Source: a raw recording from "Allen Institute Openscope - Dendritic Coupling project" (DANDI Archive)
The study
Awake head-fixed mice, free to run on a wheel, watch Gabor-patch sequences and natural movies to which they are habituated and whose patterns are violated in later sessions. Two depths of visual cortex are imaged at once to ask whether coupling between apical dendrites and somata depends on how well visual input matches predictions.

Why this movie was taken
It is one of many recordings, not chosen for what it shows. Female mouse 621603 (Rbp4-Cre;Camk2a-tTA;Ai93, 161 days), primary visual cortex, two-photon GCaMP6f in layer 5 pyramidal neurons (brighter when calcium rises). Left: nominal depth 20 µm, aimed at apical dendrites. Right: 355 µm, aimed at cell bodies. Bright cells can ghost at the same spot in the other panel. Forward movies: 'flower' 0.7-9.8 s, 'worms' 10.8-19.8 s, 'Touch of Evil' 20.8-29.8 s and 30.8-39.8 s, 'worms' from 40.8 s; 1 s blanks between. Recorded running speed is 0 throughout. 160 frames, 0-44.41 s, about 0.28 s apart, each averaging 3 raw frames (10.7 Hz). Motion-corrected and denoised by the authors. Contrast is fixed but separate per panel, with a much narrower raw range on the left, so brightness cannot be compared across panels. Scale not recorded.

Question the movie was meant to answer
How does calcium signal in each plane vary over time during habitual forward movies and blanks, and are changes in the two planes related?

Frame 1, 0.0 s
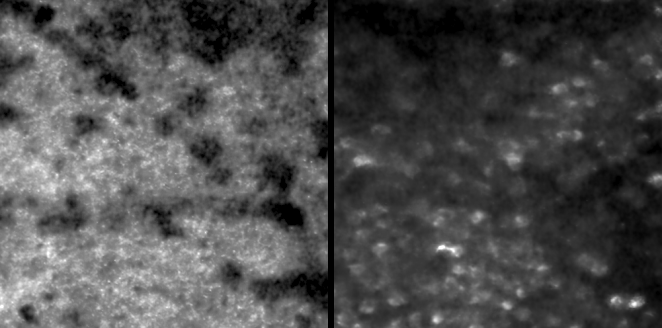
Layer 5 pyramidal neurons span the depth of visual cortex: their somata send apical dendrites up to branch into tufts in layer 1. In other work, somata collect mostly local and feedforward input while tufts receive much of the feedback that may carry predictions. Tuft calcium spikes can promote somatic bursting, and back-propagating spikes can raise tuft calcium, so coupling runs both ways. GCaMP6f reports calcium entering during this activity, smeared over several hundred milliseconds. The recording asks how the two compartments behave as a stationary mouse watches familiar movies.

The cortex is now in the blank just before 'flower'. The superficial plane holds a dense, finely speckled felt of what are probably tuft branches and spines, too intermingled to assign to individual neurons; the dark bands and patches probably mark vessels and their shadows. In the deeper plane, scattered somata stand out from hazy neuropil, some as rings because the indicator is largely excluded from nuclei. A few are much brighter, including a pair of neighbours near the lower edge and a short curved profile that could be part of a soma or a thick process. One frame cannot separate ongoing firing from strong expression or raised resting calcium, so this is only a baseline.

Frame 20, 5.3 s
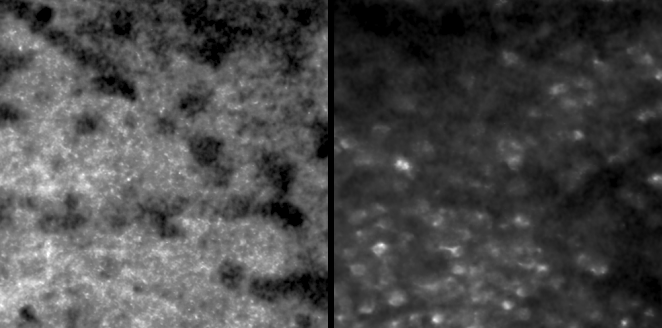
The layer 5 population fires sparsely, but with one clear early recruitment. A left-side soma is already rising at 0.3 s, before 'flower' starts at 0.7 s. About twenty cells are then bright together near 1.1 s, and they are staggered: a top soma and two near mid-field peak at 0.8-1.1 s, lower and upper-right ones at 1.4-1.7 s. By 3 s only a few remain, and afterwards one to three stand out at a time, including a left-side soma at 5.0-5.3 s. The early group fits an onset response followed by cells driven by particular image features, but one showing cannot separate drive from spontaneous firing. The wheel is still, so running does not explain it.

The pair near the lower edge has faded, so its earlier brightness was activity. The right-edge soma stays bright, suggesting strong expression or sustained calcium. The curved profile flares again from 3.9 to 4.7 s, now mainly at its rounded end rather than along its thin part, perhaps a soma beside a separate process.

The tuft plane shows no matching cell-like flashes, only a few puncta brightening from about 3 s. Mixed branches could hide cell-by-cell coupling, so its absence is not shown.

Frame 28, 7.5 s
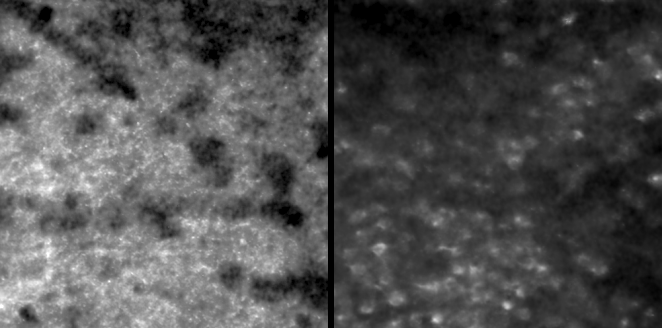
The layer 5 population keeps firing sparsely in mid-'flower', with new cells taking over as others fall silent. The left-side soma bright at 5.3 s is much dimmer by 5.6 s and near baseline by 6.1 s, a fall that fits GCaMP6f decay after a short burst. A lower-left soma peaks at 6.1 s and fades by 6.7 s, while cells near the upper right are bright at 6.1-6.4 s. A soma near the top lights at 7.3-7.5 s. The triangular lower-left soma dims only slowly, suggesting sustained calcium over a bright baseline. Such a sequence could follow image content or arise spontaneously.

The tuft felt begins to brighten slowly and broadly from about 6.4 s, and fine strands, including some beside the large vessel shadow, stand out a little more by 7.5 s. This could be calcium building in many branches at once, but the deep neuropil stays almost level until about 7.3 s, so a small focal shift is not excluded. Parent somata cannot be traced, so overlap in time with single somatic flashes does not establish coupling.

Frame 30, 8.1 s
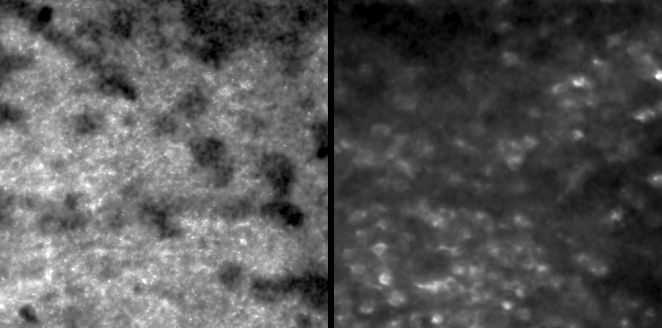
A loose group of layer 5 cells, mostly toward the right side, becomes active late in 'flower', and the tuft plane begins to take part. The soma at the upper right edge brightens sharply by 7.8 s and stays bright at 8.1 s. A neighbour begins to rise at 7.8 s and is much brighter at 8.1 s, which fits either several spikes adding calcium or a burst that began late in the earlier sample. Another cell near the right edge and one lower down also rise, while a lower-left soma lights only at 8.1 s. The flash near the top is gone by then, so active cells are still turning over. Shared drive from an image feature or a spontaneous network event could recruit this group; the sampling cannot order onsets closer than about 0.28 s.

The tuft felt is clearly brighter than at 6 s, and by 8.1 s about a dozen separate sites rise above it. The sharpest is a short segment against the large vessel shadow that has no strongly active soma opposite, so it is probably dendritic calcium. Brightening opposite the upper-right somata could be ghosting and is not evidence of coupling.

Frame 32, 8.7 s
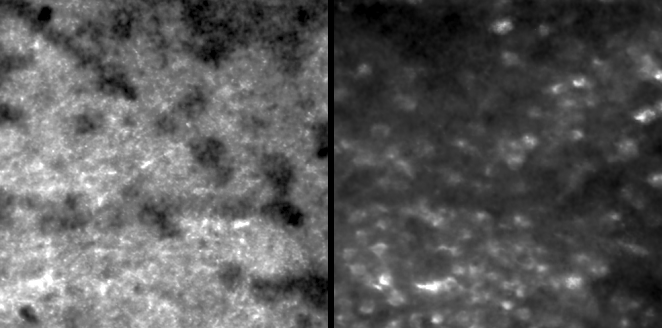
Both compartments become strongly active together late in 'flower'. The tuft plane brightens broadly, with about thirty separate sites standing out of the felt, far more than at any earlier moment. Short, oriented segments, one mid-plane and one beside the right-hand vessel shadow, are already bright at 8.4 s and peak at about 8.7 s, while a broader patch near the lower left is strongest at 8.7 s. The segments look like stretches of dendritic branch, and the patch may be several branches active together.

Among the deeper cells, where activity also peaks at 8.7 s, a soma near the top and another at the lower right rise from 8.4 to 8.7 s. An elongated soma in the lower field flares below the curved profile, which stays quiet. The right-edge neighbour stays bright, consistent with continued spiking.

No bright deep structure sits opposite the two segments, so they are unlikely to be ghosts; the lower-left patch lies opposite a bright soma and is less secure. The planes rise together across the field, by more than the weak ghosts could produce. Shared visual or feedback drive, back-propagating spikes or tuft calcium spikes could explain this, but untraced branches and this sampling cannot separate them.

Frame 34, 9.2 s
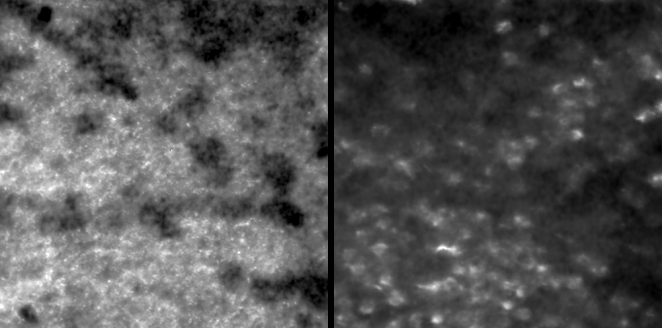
The brief joint activation is ending in both planes, although a few deeper layer 5 cells are only now starting. The short dendritic segment beside the right-hand vessel shadow is already dimmer at 8.9 s and nearly lost by 9.2 s, and the mid-plane one falls a little later, as expected of GCaMP6f decay after a brief calcium entry. 'Flower' is still playing, so this is not a response to movie offset.

In the deeper plane, total activity drops by more than half from 8.7 to 9.2 s as the lower-left soma, the elongated soma beside it and the lower-right soma fade. The lower-left tuft patch falls along with the soma opposite it, which fits either shared activity or ghosting. Meanwhile the thin part of the curved profile just above the elongated soma, faint at 8.7 s, rises at 8.9 s and is bright by 9.2 s, while its rounded end brightens less, so the thin part is probably a separate process. A right-side soma also brightens modestly.

The tufts show no clear brightening with this new deep activity. The two planes thus rise and fall together as populations, but their similar decay partly reflects the indicator, and no tuft branch is matched to its own soma.

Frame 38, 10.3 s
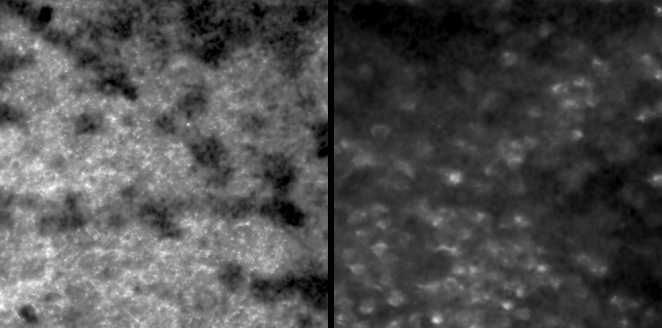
The layer 5 population quietens as 'flower' gives way to the blank at 9.8 s, but most of the fall comes before the screen changes. The top soma is nearly lost by 9.5 s and the thin curved profile has dimmed strongly, so those bursts had ended while the movie still played. The right-edge neighbour dims more gradually. A small lower-right group brightens at 9.5 s, then fades.

Activity does not stop in the blank: one mid-field soma, faint through 9.8 s, is bright at 10.1 s and still bright at 10.3 s. Its timing fits a response to movie offset, but spontaneous spiking is as plausible after one showing.

The tufts show no matching brightening opposite or around that soma. One isolated punctum stands out by 9.8 s and persists, perhaps calcium in a single spine or a branch crossing the plane. It precedes the somatic flash, so the two have no evident link; this cell's tuft may lie elsewhere or be hidden in the felt.

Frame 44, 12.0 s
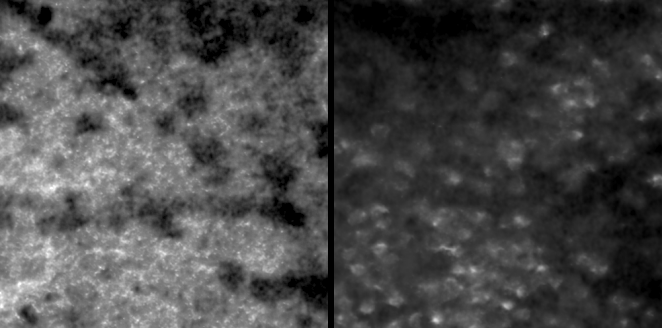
Layer 5 activity passes through successive cells as the blank ends and 'worms' begins at 10.8 s, and many are the cells that lit around 'flower' onset. A left-side soma and a small soma near mid-field are already rising at 10.6 s and peak around 10.9 s; the left-side one also rose just before 'flower', so it may anticipate the movie or respond late to the blank. Two lower somata follow, brightening at 11.2 s; one peaks at 11.5 s, and both are much dimmer by 12.0 s. Both lit at a similar delay after 'flower' onset, 0.4-0.7 s, as did the mid-field cell. This repeat in similar order with a different movie favours timing locked to movie onset over spontaneous turnover. A soma near the top, not part of the 'flower' group, becomes bright by 11.7 s.

The mid-field cell from the blank stays bright until 11.5 s, too long for one brief burst, so it probably kept spiking across the transition.

The background signal of both planes stays raised through onset and falls together by 12.0 s. A short tuft segment toward the lower right brightens slightly at 10.9 s without a bright soma opposite; a stronger spot lies opposite an active soma and is probably a ghost.

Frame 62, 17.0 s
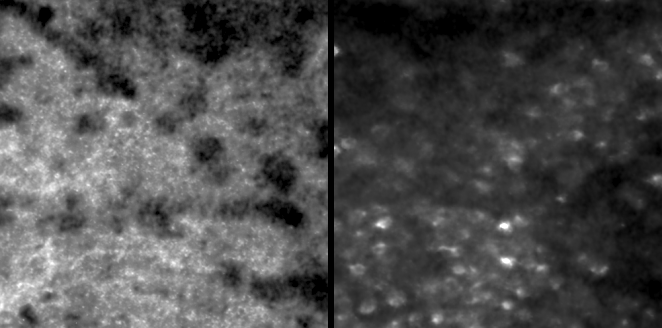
Within familiar 'worms', layer 5 firing narrows to a few strong cells separated by quieter samples. The top soma's burst ends, fading by 13.7 s. The curved lower-field profile rises from 12.8 s, is bright from 14.0 to 14.8 s and is much dimmer by 15.4 s, which suggests spikes accumulating over about a second. Its rounded end and the adjoining neck carry nearly all of this rise, while the thin far part that flared at 9.2 s hardly changes; a soma lying against a separate process remains the better reading.

A ring-shaped left-side soma flashes at 15.4 s, about 4.6 s into the movie; the same cell lit 4.3-4.6 s into 'flower'. The curved profile's rounded end also fired at similar delays in both, about 3-4 s. The repeated order extends past onset although the movies differ, so content alone is a poor explanation. After a lull at 16.2 s, three lower somata and one at the left edge are bright at 17.0 s, with no such counterpart in 'flower'.

A diffuse tuft patch appears opposite the curved cell at 14.0-14.2 s and is probably a ghost; no other tuft response is clear. Dark patches change shape from about 15.4 s, so a slight focal shift may alter which branches are sampled.

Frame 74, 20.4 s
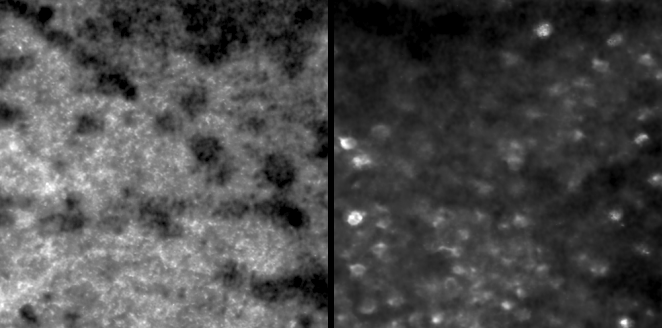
Layer 5 firing passes through a chain of left-side cells late in 'worms', then recruits a fresh, scattered set in the blank from 19.8 s. One lower-left soma dims after 17.0 s, flares again at 18.2 s and falls by 18.7 s, which fits two separate bursts. The left-edge and triangular somata are then bright together. The triangular cell is back near baseline by 20.4 s, whereas the left-edge cell stays raised for about 1.7 s, probably through continued spiking.

By 20.4 s, a ring-shaped soma, a neighbour of the left-edge cell and others near the top, right and lower-right corner have brightened. The neighbour also lit just before or around the start of 'flower' and 'worms', so it may mark the end of the blank; for the rest, a response to movie offset is plausible, but spontaneous recruitment is too.

A tuft-plane patch brightens by 18.7 s and persists exactly opposite the left-edge soma, with similar timing, so it is probably a ghost. Fainter spots also come and go opposite a lower mid-field soma, the lower-left soma and the triangular cell, each with its own soma's timing, which strengthens that reading.

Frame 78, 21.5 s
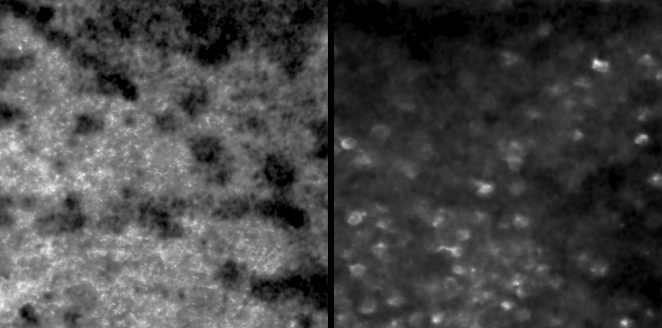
The layer 5 population hands activity from the cells of the blank to a different small set as 'Touch of Evil' begins at 20.8 s. The blank group decays at different rates. The left-edge cell's neighbour and a right-side soma are already dimmer at 20.7 s, before the movie, and the top soma is largely lost by 20.9 s. The ring-shaped and left-edge somata fade more gradually through 21.5 s, suggesting larger calcium loads or a few later spikes.

A mid-field soma and one lower down, both quiet at 20.7 s, brighten together at 20.9 s and stay bright at 21.2 s; the lower one has mostly faded by 21.5 s. This timing fits a visual onset response, though on one showing. They are not the cells that lit around 'flower' and 'worms' onsets, several of which stay silent here, so that recurring group is not an obligatory response to any movie starting. An upper-right soma follows, rising at 21.2 s and brighter at 21.5 s, perhaps driven by later content.

The tufts show no clear counterpart to these new cells, and both planes' background falls together from the blank. The patch opposite the left-edge soma fades with it, strengthening the ghost reading.

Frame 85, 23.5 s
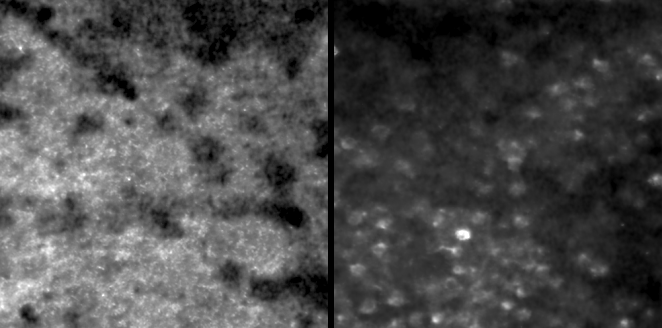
Early in 'Touch of Evil', layer 5 activity narrows from the onset group to one strongly active cell. The mid-field, upper-right and right-side somata fade between 21.5 and 22.3 s, the upper-right one steeply, as expected of GCaMP6f when firing stops. The ring-shaped soma also dims, while a small spot against its edge flashes at 22.1 s and is nearly gone by 22.9 s, probably calcium in a process crossing the plane.

A lower-field soma just above the elongated structure then rises slightly by 22.9 s, more by 23.2 s, and steeply by 23.5 s. A single spike would peak within one sample, so this accelerating climb suggests a burst of accumulating spikes. At over two seconds into the movie, it fits image content better than onset, although spontaneous bursting is possible. Its elongated neighbour dims meanwhile, so the two are not driven together.

The tufts show no clear response, and nothing brightens opposite the bursting soma. Its own tuft may lie elsewhere or be unresolved.

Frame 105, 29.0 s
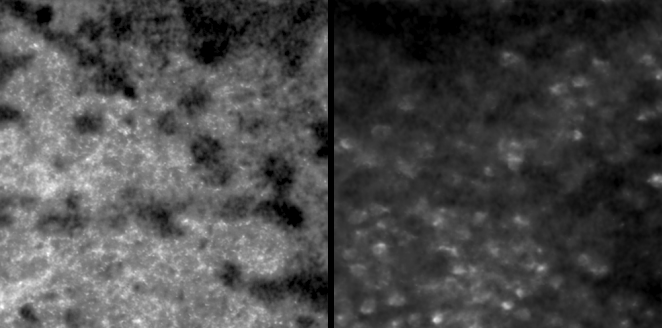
Layer 5 firing thins to brief single-cell bursts and then a near lull as 'Touch of Evil' continues. The lower-field soma, so bright at 23.5 s, is close to baseline by 24.3 s, so its burst ended soon after the last sample. A left-side soma flashes at 25.4 s and is mostly faded by 26.3 s, while a lower-left soma stays raised at both times, probably through longer firing. A small irregular structure near the top edge is bright at 27.1-27.7 s, and no strong burst appears at 28.2 or 29.0 s.

These three have fired in this order before. The left-side soma lit about 4.6 s into 'flower' and 'worms' as it does here, and the lower-left soma and top-edge structure lit about 5.4 and 6.6 s into 'flower'. Since the movies differ, the repeat points to timing within the 10 s cycle or to an internally recalled sequence rather than to one image feature, even though the onset group did not join this time.

The tuft plane shows no flash convincingly independent of these cells. Its felt gradually resolves into brighter thin strands by 28.2-29.0 s, but vessel shadows change shape and some faint deep profiles come and go too. A slow focal shift exposing other branches is therefore more likely than widespread dendritic calcium entry.

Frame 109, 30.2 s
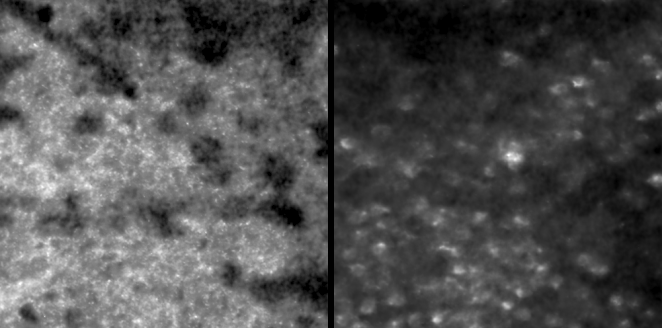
The layer 5 population comes out of its lull just before 'Touch of Evil' ends at 29.8 s. An upper-right soma and the left-edge soma rise slightly at 29.3 s and clearly by 29.6 s, so movie offset did not trigger them. The left-edge cell is already dimming at 29.9 s, while the upper-right soma holds and begins to fade only at 30.2 s, probably after a few more spikes.

In the blank, a mid-field soma, still at baseline at 29.9 s, flares abruptly by 30.2 s; that steep rise fits a burst. Its delay of up to about 0.4 s after offset suits an off-response. The soma that lit soon after 'flower' ended was a different mid-field cell and stays silent here, so a reliable off-response cell is not shown and spontaneous bursting remains possible.

The tuft background and the deep neuropil begin to climb together from about 29.3 s, a shared rise spread across both planes. A faint tuft spot opposite the mid-field soma appears with it and is probably a ghost. The vessel shadow beside these cells again changes outline, consistent with continuing focal drift.

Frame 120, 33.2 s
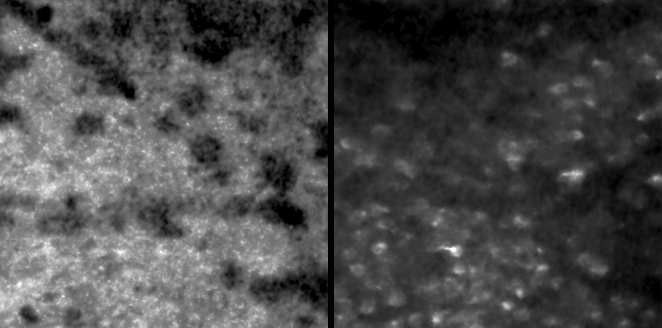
The second showing of 'Touch of Evil' begins amid a brief, broad burst of layer 5 firing, which then collapses to a few cells. A top soma, a left-side soma and a lower-right group jump at 30.7 s, in a sample that may straddle the 30.8 s start; by 31.3 s two left-side somata, small mid-field cells and a lower soma have joined. About a dozen of these also fired around 'flower' onset, in nearly the same order, and several around 'worms'. Onset-locked recruitment therefore fits better than leftover activity from the blank. Yet the first showing of this same movie did not recruit them, so movie content is unlikely to be the cause; internal state or expectation may decide. An upper-right and a small top soma follow, then a lull at 32.7 s.

At 33.2 s the curved lower-field profile flares at its rounded end, along with a right-side cell. The cell that burst in the first showing was its neighbour, not this one; this one fired strongly about 3-4 s into 'flower' and 'worms'.

The tuft background peaks with the deep population at about 30.7-31.0 s and a few tuft sites without bright deep partners brighten slightly, so the broad burst does have a weak plane-wide tuft counterpart.

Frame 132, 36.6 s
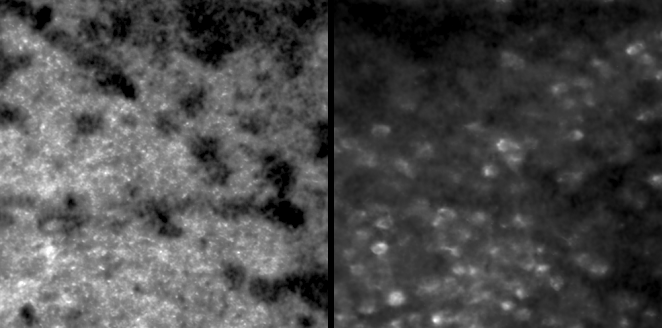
Layer 5 firing moves from the curved lower-field cell to successive partners as the second 'Touch of Evil' continues. Its rounded end stays bright through 34.4 s, then fades over about a second, so it probably kept spiking until then. The right-side cell dims by 33.8 s but flares again at 34.4 s with a soma above it, pointing to two bursts. A left-side soma flashes at 35.5 s and is gone by 36.0 s, while a lower-left soma climbs and is brighter at 36.6 s.

This is the same pair that fired in the first showing at nearly the same delay. It does not single out this movie's images, though: the left-side soma also lit about 4.6 s into 'flower' and 'worms', and the lower-left one about 5.4 s into 'flower'. An upper-right soma that joins by 36.6 s likewise lit 5.4-5.7 s into 'flower'. Timing since movie onset, or a recurring internal sequence, explains these repeats better. Two mid-field cells also join by 36.6 s; one belongs to the onset group, so it can fire at more than one delay.

In the tuft plane, a thin streak fades with the curved cell exactly opposite, so it is probably a ghost. A patch appearing by 35.5 s lies opposite a bright left-side soma and is equally insecure.

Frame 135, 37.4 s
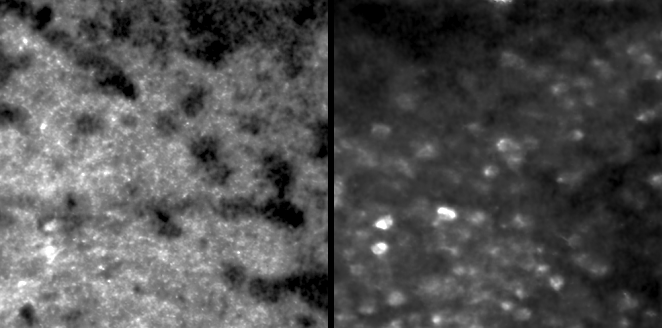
Layer 5 activity passes from the mid-field pair to a left-side trio about six seconds into the second 'Touch of Evil'. The mid-field somata peak together at 36.9 s and are much dimmer by 37.4 s, as after a brief shared burst, while the upper-right soma also fades. A curved soma then rises slightly at 36.9 s and steeply by 37.1 s. A left-side neighbour climbs mostly between 37.1 and 37.4 s, beside a cell that was already active and brightens more gradually. Staggered onsets fit sequential recruitment better than one synchronous event.

A structure at the top edge brightens by 37.4 s, about 6.6 s into the movie. It is not the one that lit near this delay in the first showing, which stays silent now, and no comparable trio fired then. The repeated sequence therefore gives way to activity particular to this showing.

Tuft-plane spots brighten opposite two of the trio, probably ghosts. The equally bright curved soma has no obvious counterpart, so ghosting is not uniform and some dendritic signal cannot be excluded. The tuft background also climbs with the deep neuropil, and spots appear beside the upper-left vessel shadow with no strong soma opposite, so genuine tuft calcium is probably rising.

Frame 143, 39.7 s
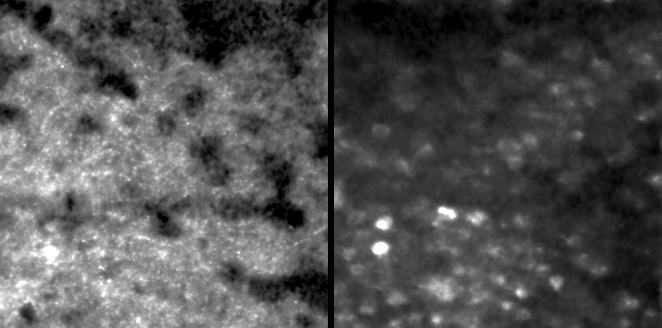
Both planes reach a joint peak at 37.7-38.0 s, late in the second 'Touch of Evil', after which the left-side layer 5 group stays active and a brief burst passes through two lower-right somata. The one with a visible process is brightest at about 38.0 s and has mostly faded by 38.8 s, whereas its lower neighbour peaks around 38.5 s and nears baseline by 39.4 s. Another lower soma flashes at 39.4 s. The lowest of the left trio stays intense for over two seconds, longer than one short burst would last. Its upper partner and the curved soma dim, then recover by 39.7 s as a cell beside the curved soma rises, suggesting renewed firing before movie offset.

At the joint peak the tuft background is raised and about ten separate sites brighten, several around the upper vessel shadows with no bright soma opposite. This is the broadest tuft activation since 'flower' at 8.7 s, and again it accompanies strong deep activity, by shared input or by spikes invading tufts.

A long thin strand near the right-hand vessel shadow appears by 38.8 s with no bright deep partner; it could be an active dendrite, though focal drift is possible. The spot opposite the trio's upper cell is mostly lost by 39.7 s though that soma is bright, weakening my ghost reading there.

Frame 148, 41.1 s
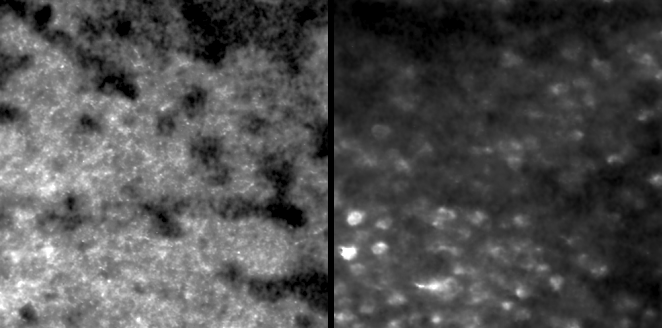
The left-side layer 5 group falls silent around the end of 'Touch of Evil' at 39.8 s, and a different set ignites as 'worms' begins at 40.8 s. The trio and curved soma decay steadily from 39.9 s, as GCaMP6f should when spiking stops. No new strong soma appears in the blank, unlike earlier blanks, which weakens the case for a reliable off-response. By 41.1 s two somata farther left flare within one sample, suggesting bursts soon after onset. The elongated lower-field cell and its process rise faintly by 40.8 s, then steeply. It last flared late in 'flower' and late in 'Touch of Evil' but was silent in the first 'worms', and the cells that lit around that first onset are quiet now. The same familiar movie thus starts with a different population, so its images alone do not set who fires.

Several short tuft segments near the upper vessel shadow brighten at 39.9-40.2 s, then fade, with no bright soma opposite. This is probably genuine dendritic calcium, perhaps in related branches receiving local or feedback input. It comes just after deep activity passes a second peak at 39.7 s, while the tuft background is still high, so it is not clearly separate from the deep population. The lower-left tuft patch fades with its opposite soma, supporting ghosting there.

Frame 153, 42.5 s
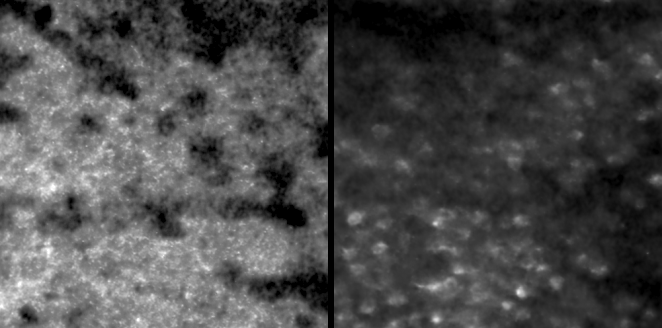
A brief chain of layer 5 bursts follows 'worms' onset, then the population quietens while the movie still plays. The two left-side somata that lit first peak at about 41.3 s and decay separately: the triangular one starts to dim at 41.6 s and is much dimmer by 41.9 s, whereas the one above it holds to 41.6 s, then fades, probably after a few more spikes. The elongated cell also dims. A mid-left soma and a small spot on it rise together from 41.3 s and peak at 41.6 s; the spot remains visible afterwards only because its resting signal is bright, so it may be a neighbouring process with strong expression. A lower-right soma flares at 41.6 s and fades more slowly.

The two lower somata that lit 0.4-0.7 s into the first 'worms' are other cells and stay quiet here. The repeat of this movie therefore gives no support for image-driven firing at this delay; state or position in the session may select the cells.

The tufts show no clear independent transient. Spots appear opposite both left-side somata, the mid-left soma and the lower-right soma, each with its partner's timing, so they are probably ghosts.

